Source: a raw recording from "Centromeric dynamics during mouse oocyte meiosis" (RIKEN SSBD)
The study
The collection contains confocal time-lapses of mouse oocytes, made to follow SUMO, PIAS ligases, Sgo2 and PP2A at centromeres, and centromeric cohesion, during meiosis.

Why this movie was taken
It is one recording of the Sgo2 set, not selected for what it shows. One live oocyte expresses Sgo2-SunTag (green; SunTag is a repeated peptide tag generally used to amplify a fluorescent signal) and H2B-mCherry (magenta, chromosomes). No mutation, drug or other treatment is stated. Left: fluorescence, maximum projection of 10 planes 2.5 µm apart, so signals at different depths overlap. Right: transmitted light, middle plane only. Field 30 µm, 0.085 µm per pixel. 141 frames about 2.1 min apart, from 0 to 293.9 min; time zero is the first frame, and the meiotic stage then is not recorded. Images are smoothed, gamma 0.8, with one fixed contrast per channel, so weak green may be mostly background; bleaching is uncorrected. Jumps of the whole field are probably the microscope re-centring.

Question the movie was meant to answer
Where is Sgo2 relative to the chromosomes, and does its signal change in place or strength over the recording? (Inferred from the record.)

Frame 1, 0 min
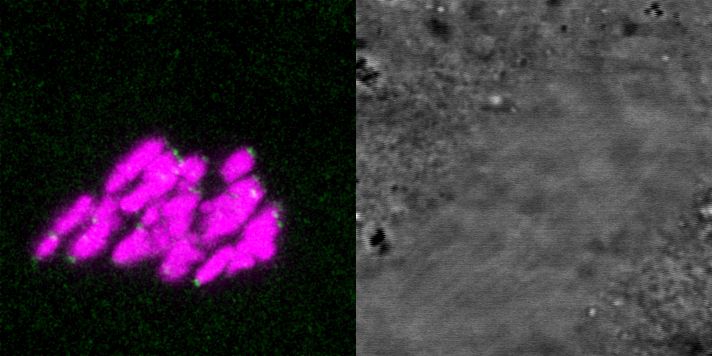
The oocyte is segregating its chromosomes with a spindle that, in mouse, forms without centrioles. In meiosis I, crossovers and arm cohesion hold each homologous pair together as a bivalent, and microtubules pull its two centromere pairs toward opposite poles. At anaphase I, separase cleaves the cohesin subunit Rec8 along the arms. Other work shows that Sgo2 recruits PP2A to centromeres, keeping Rec8 there dephosphorylated and resistant to separase, so sister chromatids stay joined until meiosis II. The movie asks where Sgo2 sits on these chromosomes and whether that changes over time.

The oocyte is probably in late prometaphase or metaphase I. H2B-mCherry shows condensed, elongated chromosomes, many lying roughly parallel in a broad, uneven group, as expected of bivalents stretched between poles. They lie in a smooth zone flanked by granular cytoplasm, consistent with a spindle that excludes organelles and runs along the chromosomes' long axes. Sgo2-SunTag forms small foci, mostly at chromosome tips. Mouse chromosomes are telocentric, so these are most likely centromeres facing the poles. The foci are faint, and projection overlap prevents counting bivalents or assigning every spot. No separation into two sets is visible, so homologs are apparently still joined.

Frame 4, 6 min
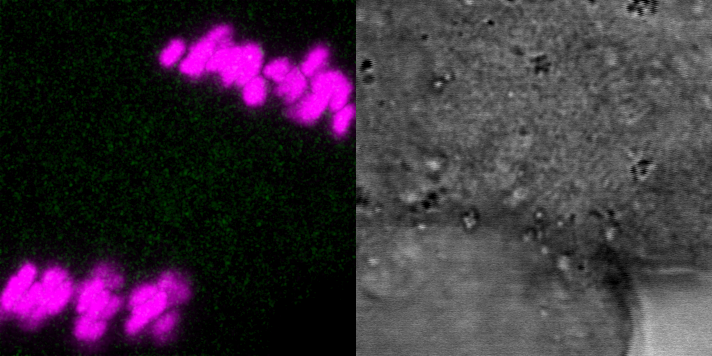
The oocyte has gone through anaphase I, so the first frame was probably at or just past anaphase onset, later than I suggested. By 2 min the homologs have parted into two sets about 11 µm apart, by 4 min roughly 20 µm, and by 6 min about 24 µm. The abrupt release fits separase cutting arm Rec8, with spindle forces, probably including spindle elongation, driving the sets apart.

Sgo2-SunTag leaves the centromeres during this movement. At 2 min the remaining foci lie mainly at poleward tips, as expected for centromeres leading, and their total signal is already less than half that of the first frame. By 4 min only faint specks remain at the leading edges, and by 6 min almost none. Sgo2 is read in its own channel, so bright chromatin cannot hide it, and the diffuse cytoplasmic signal does not fall, so bleaching is unlikely. In other work most endogenous Sgo2 is displaced from pericentromeres at meiosis I exit [PMC12436617]; whether it is released or degraded is not shown. Its loss does not show that sister cohesion has ended.

By 6 min one set occupies a rounded, organelle-poor bulge with a notch at its edge, probably the forming first polar body and cleavage furrow. Complete cytokinesis is not shown.

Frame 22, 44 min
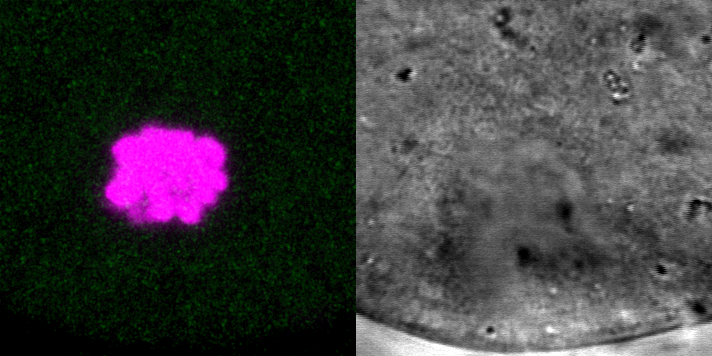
The oocyte appears to have finished dividing and is passing from telophase I toward meiosis II without rebuilding a nucleus. By 13 min a continuous boundary separates it from a smaller neighbouring compartment, most likely the first polar body, though one plane cannot exclude a remaining bridge. The set followed afterward lies in granular cytoplasm and is probably the oocyte's own.

Its chromosomes first form a plate about 14 µm wide, then draw together into a mass roughly 10 µm wide by 44 min. They move nearer the cortex mainly between 13 and 19 min, reaching about 10-11 µm from it, then settle back by roughly 3 µm by 44 min. An organelle-poor zone reaches from them to the cortex at 19–25 min, probably the remnant spindle, which may shorten and reorganize for meiosis II. H2B-mCherry stays dense and lobed, so the chromosomes remain condensed; in other oocytes, renewed CDK1 activity prevents interphase.

Sgo2-SunTag is not detectable at centromeres: in its own channel the chromatin is no brighter than the surrounding cytoplasm, and slightly darker at 17–25 min. Meanwhile the diffuse cytoplasmic signal grows by roughly 40% between 13 and 44 min. The reporter is therefore present but not bound, so the oocyte probably lacks the centromeric signals that recruit it.

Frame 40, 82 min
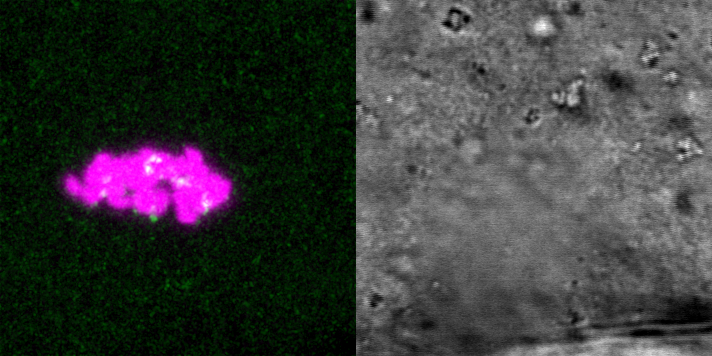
The oocyte appears to be entering prometaphase II, and Sgo2 is accumulating on its chromosomes again. Between 50 and 69 min the compact chromosome mass flattens from about 8 to 5.5 µm thick. It then widens to about 14 µm by 82 min, when gaps and separate lobes open within it. Spindle microtubules are probably pulling chromosomes out of the cluster as the meiosis II spindle organizes; the organelle-poor zone between them and the cortex is consistent with this, but no microtubules are labelled.

Sgo2-SunTag returns abruptly: almost nothing stands out at 76 min, several foci are present at 78 min, and their total signal grows more than fourfold by 82 min. They lie over the chromosomes and at their edges and are probably centromeres, though projection prevents pairing each spot with a chromosome. The diffuse cytoplasmic signal hardly changes, so this is binding rather than a sudden rise in expression, and it rules out bleaching as the sole cause of the earlier loss. In mouse meiosis I, Mps1 and Bub1 kinase activities place Sgo2 mainly at the centromere and pericentromere respectively [PMC5612927], so renewed kinase activity may underlie this reloading. The foci do not reveal whether PP2A is present or protecting cohesin.

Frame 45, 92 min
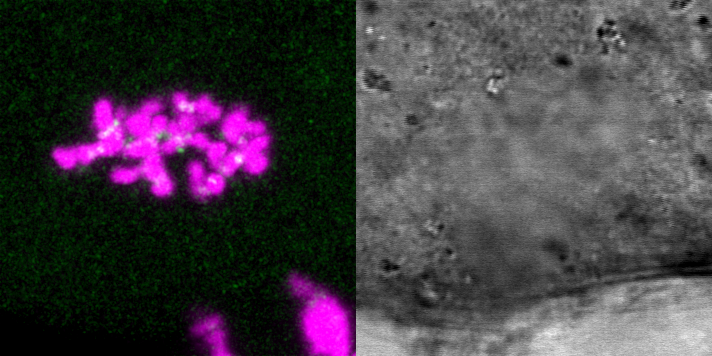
The oocyte is well into prometaphase II, and its chromosomes are being resolved from a cluster into individuals. Between 82 and 92 min the group widens from about 14 to 18 µm and deepens from about 6.5 to 9 µm, with gaps opening progressively and rod-shaped arms projecting outward. Growing spindle microtubules, with motors acting on chromosome arms and kinetochores, are probably spreading them. The group stays about as far from the cortex, within the organelle-poor zone, so this is spreading rather than migration.

Sgo2-SunTag keeps loading: total focus signal rises about 1.6-fold between 82–84 and 86–90 min, while the diffuse signal stays level. The foci also become easier to place: by 86–92 min several lie in a band through the group's interior, while others remain near its edges. Centromeres turned toward the spindle with arms pointing outward would explain the inner band, but projection leaves orientations uncertain.

Condensed H2B-mCherry bodies come into view beyond the oocyte boundary, most likely first polar body chromosomes. They carry at most a few faint Sgo2 spots, far weaker than most of the oocyte's own, and the diffuse signal around them is also much weaker than in the oocyte.

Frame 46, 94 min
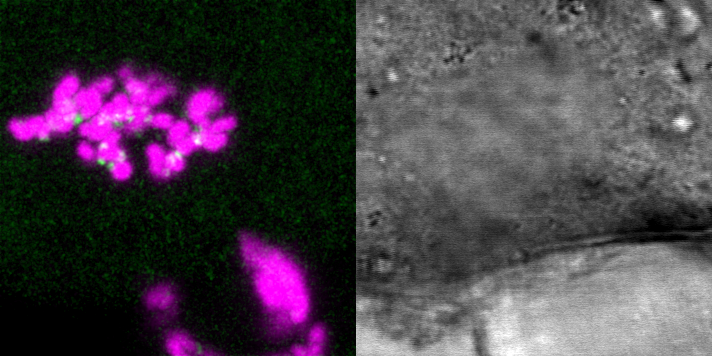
The oocyte remains in prometaphase II, with its chromosomes still being pulled apart into individuals rather than aligned. The group changes little in overall size, about 19 µm wide, but a gap near one end deepens, so a small cluster is now joined to the rest by only a narrow stretch of chromatin. Uneven spindle forces could do this, though a modest tilt of the group could also open it.

Sgo2-SunTag foci persist, and several now sit where neighbouring H2B-mCherry lobes meet, with the lobes diverging from them. Meiosis II chromosomes would look like this if sister arms, freed of cohesion at anaphase I, splayed from centromeres that still hold together. However, centromeres of different chromosomes overlapping in projection could look the same.

The presumed polar body chromatin remains in condensed masses with little distinct Sgo2; more of it appears mainly because the field shifted.

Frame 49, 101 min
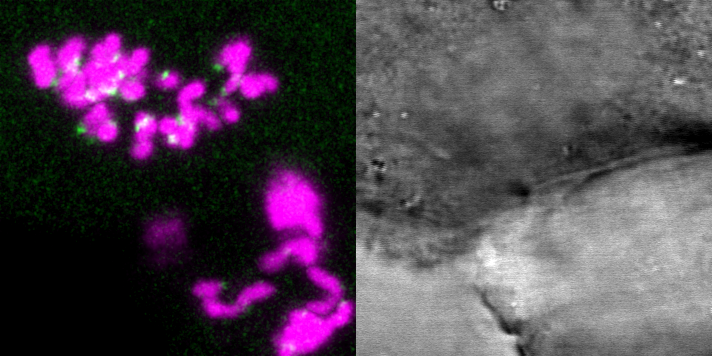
The oocyte is still in prometaphase II and is dispersing its chromosomes further, with no sign of a metaphase plate. The H2B-mCherry group spreads from about 19 to 21 µm wide. Its interior opens into a tight cluster and a looser chain, with one small body in the gap carrying its own Sgo2-SunTag focus. Sgo2 therefore stays on chromosomes as they separate, as expected for centromeres. At 99 min, several foci lie along a thin chromatin strand between lobes, perhaps pericentromeric chromatin stretched by microtubules, though neighbouring chromosomes overlapping in projection could mimic this. Total focus signal is about a third higher at 101 than at 94 min, so loading probably continues, although single frames fluctuate.

The gap between the chromosomes and the cortex narrows by roughly 3-4 µm, mostly by 99 min. The spindle may be moving outward, but rolling of the oocyte or a focus change could contribute.

The presumed polar body chromatin includes slender, bent chromosomes as well as dense masses, and by 101 min several carry faint but distinct Sgo2 foci. The polar body's chromosomes therefore also bind Sgo2, from a diffuse pool several times weaker than the oocyte's.

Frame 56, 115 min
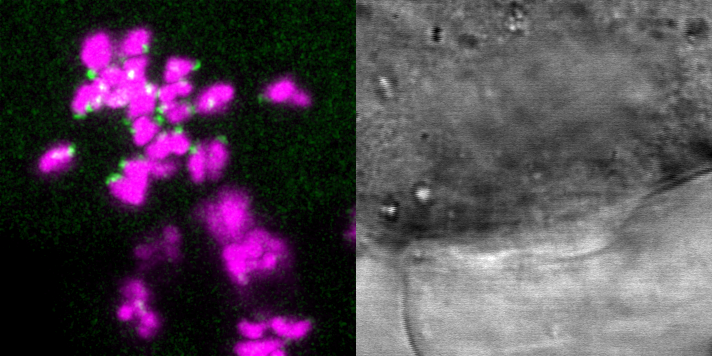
The oocyte is still in prometaphase II, and its chromosomes are moving individually and regrouping before alignment. Two elongated bodies, about 3-4 µm long, leave opposite ends of the group, one clearly apart by 105 min and the other by 107–109 min. The rest reshapes between 111 and 115 min, narrowing to roughly 14 µm but deepening to 15 µm. Growing microtubules capturing centromeres probably drive this, but the cell boundary also tilts, so rolling may add to the reorientation. No plate is evident.

Sgo2-SunTag now caps single chromosome tips convincingly, as expected for telocentric centromeres, and its total signal is still climbing, by roughly a quarter over the interval. Both outliers carry their focus mainly on the end facing the group, while at 109–111 min a compact row carries many of its foci on the side facing the main cluster. This supports centromeres turned toward the spindle with arms outward. The earlier thin strand has come apart into separate bodies, favouring neighbouring chromosomes over stretched pericentromeric chromatin.

The presumed polar body chromosomes also rearrange and carry distinct Sgo2 foci. At 103–107 min one bent chromosome has its foci between two lobes, as sister arms splayed from joined centromeres would look.

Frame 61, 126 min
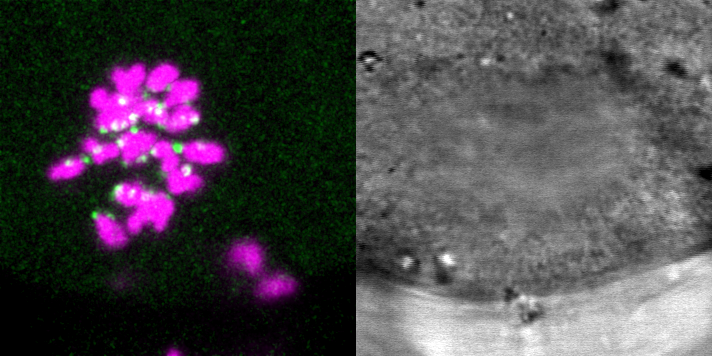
The oocyte is gathering its chromosomes around the meiosis II spindle, turning dispersal into congression, though no straight plate has formed. Including outliers, the H2B-mCherry group shrinks from about 23 to 15 µm across. One outlier is drawn in by roughly 4 µm between 120 and 122 min, while the opposite one closes up more gradually by 126 min. Microtubules captured at centromeres probably pull them in.

Sgo2-SunTag marks the leading, inward-facing ends of both, and by 122 min many chromosomes point foci inward and arms outward. This strengthens the earlier centromere-in reading. It could be a belt around the spindle or an early plate tilted toward the viewer; projection cannot decide.

At 122–124 min one isolated chromosome carries two adjacent Sgo2 foci at one end, with a cleft along its body. These are probably sister centromeres still held together, with arms already freed. Total focus signal rises by about another 30% to 126 min, and the brightest foci reach the top of the display range, so the true rise may be larger. Sgo2 is thus still loading while chromosomes congress, perhaps because many kinetochores are not yet stably attached.

Polar body chromatin largely leaves view as the cell outline changes, probably because the oocyte rolls, which may also contribute to the chromosomes' apparent regrouping.

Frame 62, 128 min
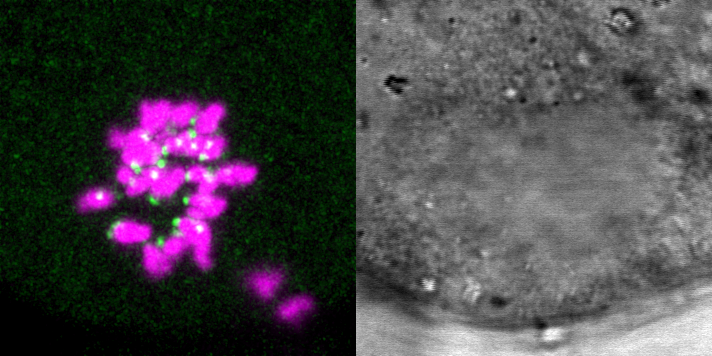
The oocyte is still in prometaphase II, with its chromosomes shifting around the spindle while the group as a whole neither tightens nor forms a plate. After the common shift of the field, the H2B-mCherry group remains about 15 µm across, so the gathering seen up to 126 min has at least paused.

Most rearrangement is at the end nearer the polar body chromatin, where chromosomes border a clearer central space. Several Sgo2-SunTag foci face into it, which supports centromeres turned toward a spindle seen partly along its axis, though projection could create the same ring.

One chromosome there is an exception, carrying its foci on the outward end. It may have moved roughly 2 µm with its centromeres leading, as a microtubule pull would do, but a neighbour that rotated could be mistaken for it. The outlier beside it now shows its brightest focus over its body rather than at the inner tip, probably because it tilted. Overall, Sgo2 stays on centromeres without clear brightening.

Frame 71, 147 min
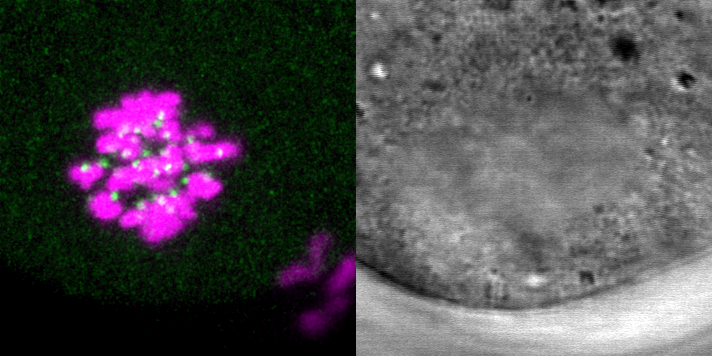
The oocyte is still in prometaphase II, and its chromosomes are closing up into a rounded rosette. The H2B-mCherry group shortens from about 15 to 13 µm along one axis, mostly by 134 min, while its width falls only slightly; gathering has resumed modestly after the pause. Chromosomes ring open spaces at 139-143 min, then lie more across the interior by 147 min. This fits a belt around the spindle or a plate seen obliquely. In meiosis I mouse oocytes a similar belt precedes biorientation, but tilt could also explain the filling.

The chromosome that carried its Sgo2-SunTag outward at 128 min shows it facing inward at 139 min, mainly outward at 141 min, on both ends at 143 min, and inward at 147 min. It may be pivoting as microtubule attachments are made and lost, but two overlapping chromosomes, or rotation in depth, could mimic this. Another, projecting outward, keeps a focus along its body. Sgo2 remains on centromeres but has stopped accumulating: its total signal holds until about 141 min and is perhaps a tenth lower by 147 min.

Polar body chromatin leaves view and returns, so the oocyte is probably still rolling or shifting in focus.

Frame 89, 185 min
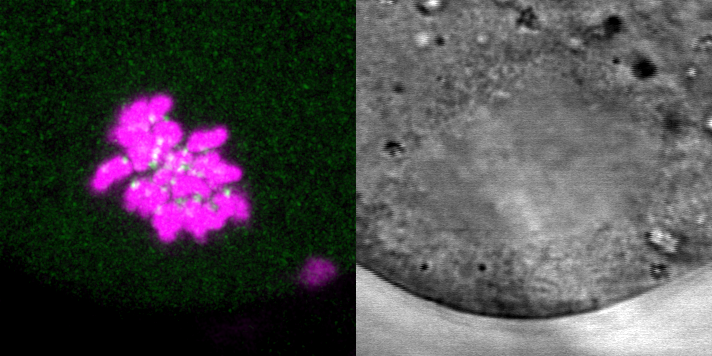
The oocyte is still working toward metaphase II, and its chromosomes may now be settling into a loose plate. The H2B-mCherry group remains about 13 µm wide, but its layout keeps changing: a cleft sets one cluster apart at 166 min, a ring-like opening shows near the opposite end at 172-178 min, and by 185 min both have largely closed. The group is then drawn out along one axis, with a chromosome projecting from each flank. Microtubules pulling sister kinetochores toward opposite poles would centre chromosomes this way, and the group sits mid-zone in the organelle-poor, presumed spindle region. Polar body chromatin sweeps in and out of view, however, so rolling could present the same group at a new angle.

By 185 min Sgo2-SunTag foci run mainly through the group's interior, arms pointing outward on both sides; both projecting chromosomes carry theirs near the inner end. Sgo2 stays centromeric, but total focus signal is nearly a fifth lower than around 147 min, while the diffuse cytoplasmic signal keeps rising. Centromeres therefore probably hold less Sgo2 as chromosomes become attached, though bleaching of stably bound molecules or changed depth could contribute. Sisters show no separation into two sets.

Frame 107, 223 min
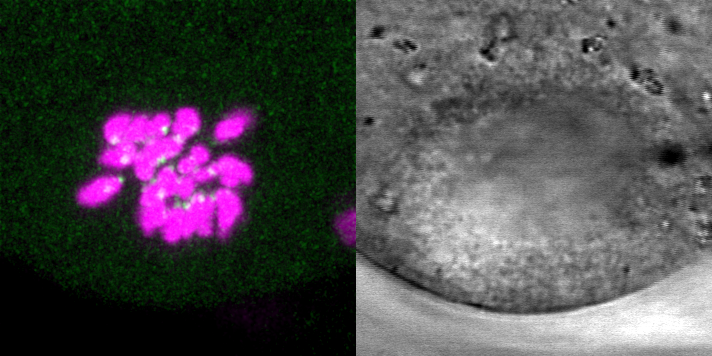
The oocyte remains in meiosis II without anaphase, and its chromosomes keep shifting rather than settling, so my suggestion at 185 min of a loose plate taking shape is weakened. The H2B-mCherry group packs into rows at 191 min, opens along several clefts at 204 min, partly closes by 216 min, then loosens again to about 15 µm across, counting a detached chromosome on each flank. Attachments that are still turning over could cause this, but a plate seen nearly end-on from a rolling oocyte could also look like a changing rosette. Polar body chromatin again enters and leaves view.

A gap crosses the group at 223 min, but it is unlikely to be sister separation: Sgo2-SunTag foci line the group's interior, with arms pointing outward, whereas anaphase centromeres would lead away from the gap. One flanking chromosome carries its focus at its inner tip. Foci stay distinct, but their total signal falls by about another fifth, mostly by 202–210 min, while the cytoplasmic signal does not fall. The earlier dimming was thus part of a slow decline, perhaps because checkpoint kinases that recruit Sgo2 quieten as kinetochores attach. Sgo2 nevertheless persists at centromeres, consistent with cohesion still intact.

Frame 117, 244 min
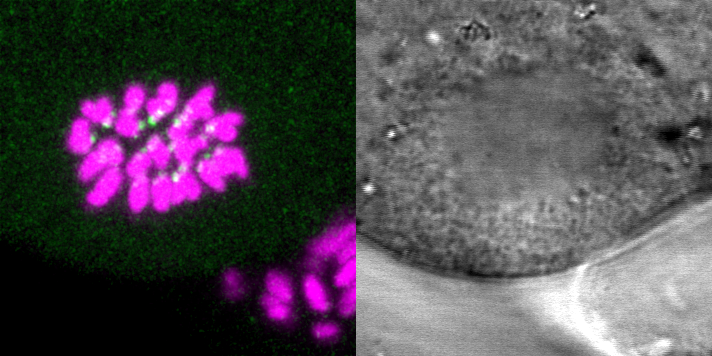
The oocyte is most likely holding its chromosomes in a metaphase II-like arrangement viewed nearly along the spindle axis, so the changing layout I read at 223 min as unsettled need not mean that alignment is failing. The H2B-mCherry group stays about 15 by 11 µm, but the chromosomes spread evenly within it. The two detached flankers gain neighbours by 229-233 min, and by 237-239 min roughly 20 bodies, near mouse's haploid 20, form an outer ring of arms around a few inner ones. Balanced pulling on sister kinetochores, with arms pushed outward, would do this; a flat plate and a belt look alike in projection.

Sgo2-SunTag sits mainly at the inward ends. At 233 min one chromosome has two lobes diverging from a focus at its inner tip, supporting sister arms free but centromeres joined. Foci show no sustained change, and no anaphase has begun.

At 244 min the interior looks more crowded as the polar body swings into view, so tilt is likely. Its condensed chromosomes show no distinct Sgo2 foci.

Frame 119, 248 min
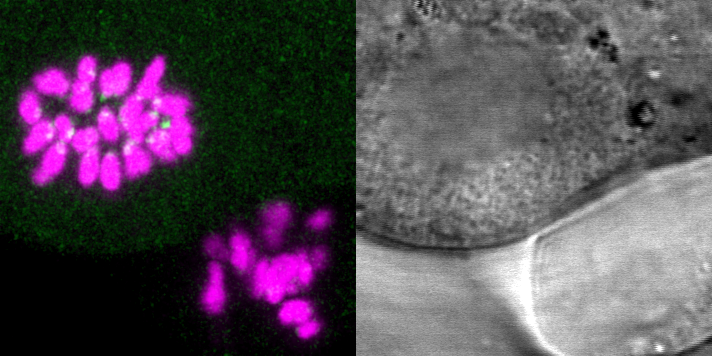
The oocyte is still holding a metaphase II-like arrangement, with chromosomes shifting locally and no anaphase. The H2B-mCherry group stays about 15 by 11 µm and keeps its distance from the cortex, about 11 µm from the group's centre, once the common field shift is discounted. The interior that looked crowded at 244 min opens again by 246 min, leaving one short chromosome standing alone among the outer ring. Such a fast reversal fits a small tilt or small chromosome movements better than loss of alignment.

At the end nearer the polar body, several chromosomes close around a small space, with bright Sgo2-SunTag foci facing into it at 246-248 min. This again suggests centromeres turned inward, though projection could bring separate foci together. Foci elsewhere in the group dim, notably at the inner tips of the row farthest from the polar body. Because the change is uneven, a change in depth is likelier than general Sgo2 loss.

The polar body chromosomes remain condensed, rearrange among themselves and carry a few weak Sgo2 foci. The diffuse signal around them is several times weaker than in the oocyte, so a small Sgo2 supply could limit loading there.

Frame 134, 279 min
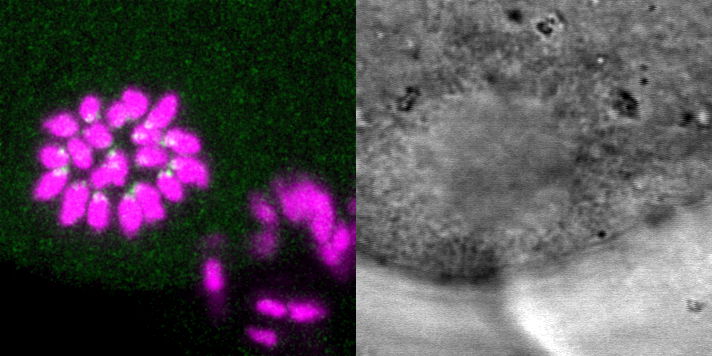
The oocyte is holding a steady metaphase II-like arrangement with no anaphase. The H2B-mCherry group rounds slightly, from about 15 by 11.5 to 15 by 12.5 µm. Roughly 20 chromosomes keep an outer ring around several inner ones, and the elongated outer chromosome and the cortex-facing row hold similar places while inner ones shift. Balanced microtubule pulling would keep them centred. Unfertilized mouse oocytes normally arrest here, with Emi2 blocking the APC/C, though this movie cannot show that block.

Sgo2-SunTag stays mainly at inward tips. Foci are bright again in the cortex-facing row at 258 and 273 min, and the crowded end resolves into chromosomes with separate foci at 265 min. Total focus signal fluctuates around a level value, so uneven brightness reflects depth or overlap better than loss.

Polar body chromosomes reshuffle between frames from 258 to 273 min, while the polar body outline and oocyte ring change little. They are probably not held by an organized spindle, so I leaned too heavily on whole-oocyte rolling to explain their movements. Their weak Sgo2 foci, visible at 250–260 min, come close to background by 273–279 min, although depth changes could contribute.

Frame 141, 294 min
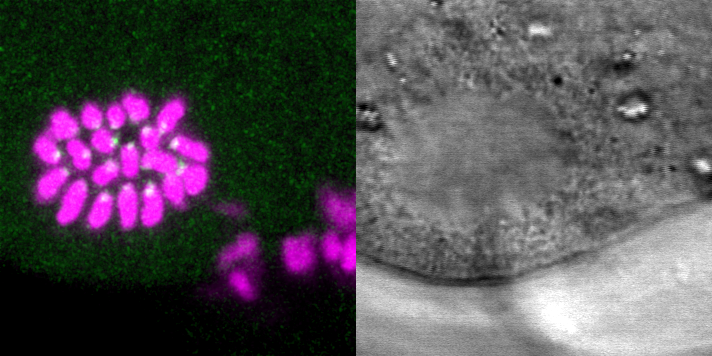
The oocyte ends the recording still holding its chromosomes in a metaphase II-like array, with no anaphase, consistent with the normal arrest. The H2B-mCherry group stays about 15 µm across and flattens only slightly, from 12.5 to 11.5 µm, and about 20 bodies can be distinguished. The V-shaped inner body of 279 min resolves into two bodies by 290 min. Since the count stays near the haploid 20, these are probably overlapping chromosomes rather than sisters separating. The outer chromosome that looks stretched at 281 min likewise resolves into two, so some of its earlier elongation was probably overlap.

Sgo2-SunTag stays mainly at inward tips, most clearly in the cortex-facing row, and one bright inner focus at 292 min is transient. Across the movie, visible Sgo2 is lost at anaphase I, returns at 78 min, peaks near 126 min, declines by roughly 40% to about 205 min and then holds level on joined sisters. Cohesion and PP2A are not directly shown.

The polar body chromosomes keep reshuffling, without an ordered array, and their Sgo2 is now close to background.

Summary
The oocyte segregates homologs, then holds sister chromatids together at their centromeres for meiosis II. The first frame probably caught anaphase I onset: elongated chromosomes carried faint Sgo2-SunTag foci, mostly at their tips. Homologs parted by 2 min, presumably as separase cut arm cohesin, and were about 20 µm apart by 4 min. Distinct Sgo2 foci disappeared by 4-6 min, and a boundary enclosed the presumed polar body by 13 min. The oocyte's chromosomes stayed condensed, compacted by 44 min and reopened at 69-82 min without forming a nucleus.

Sgo2 foci returned abruptly at 78 min and brightened until about 126 min as the chromosomes spread, probably pulled by a new spindle. Chromosomes scattered to about 23 µm, gathered by 126 min, and rearranged for much of the next 100 minutes while the focus signal slowly fell. From about 237 min, roughly 20 bodies held a metaphase II-like ring-and-centre array, with Sgo2 mainly at inward tips. No anaphase II followed by 294 min, consistent with normal arrest.

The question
The movie answers this largely. Sgo2 sits at chromosome ends in the first frame and, in meiosis II, mostly at inward-facing tips (126, 223 and 294 min), as expected for telocentric centromeres; no kinetochore marker confirms this. Its signal clearly changes. Foci vanish by 4-6 min and stay undetectable until 76 min, when chromatin is no brighter than cytoplasm in Sgo2's own channel, so they were not merely hidden. They return at 78 min, rise more than fourfold from 82 to about 126 min, decline by roughly 40% to about 205 min, then hold level. Diffuse cytoplasmic signal rises over the recording as a whole, and the foci brighten and then level off under the same illumination, so bleaching alone explains none of this, though it may add to the decline. Another oocyte of the set (L10) shows the same loss, return, peak and decline. In other work, most endogenous Sgo2 also leaves pericentromeres at meiosis I exit and is recruited again toward metaphase II [PMC12436617]. Display clipping makes the peak an underestimate. Movement within the centromere is unresolved, as are PP2A and cohesion.

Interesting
1. Total focus signal at 126 min is about seven times that at 0 min. The first frame was probably already depleted: in L10, metaphase I foci are nearly as strong as its meiosis II peak and lose about half their signal in the 15 min up to the first parting of homologs. A growing reporter pool may add. If Sgo2 leaves before separase finishes, protection would depend on what remains. Image securin or a separase sensor with Sgo2 at shorter intervals.

2. Polar body chromosomes do bind Sgo2: distinct foci at 97-118 min, weaker at 250-260 min and near background by the end, while they keep reshuffling. The diffuse signal there is several times weaker than in the oocyte and does not grow. A small supply may limit loading, or kinase activity may fade. Image full stacks with microtubules, and stain for Bub1 and phosphorylated H2A.

3. Sgo2 peaks as scattered chromosomes gather, then falls for over an hour before the inward-centromere ring becomes steady. In meiosis I, Mps1 and Bub1 kinase activities recruit Sgo2 [PMC5612927]; they may fall in meiosis II as attachments form, but bleaching of bound Sgo2 or depth could contribute. Track kinetochores in 3D with labelled tubulin, and test whether depolymerizing microtubules restores the peak.

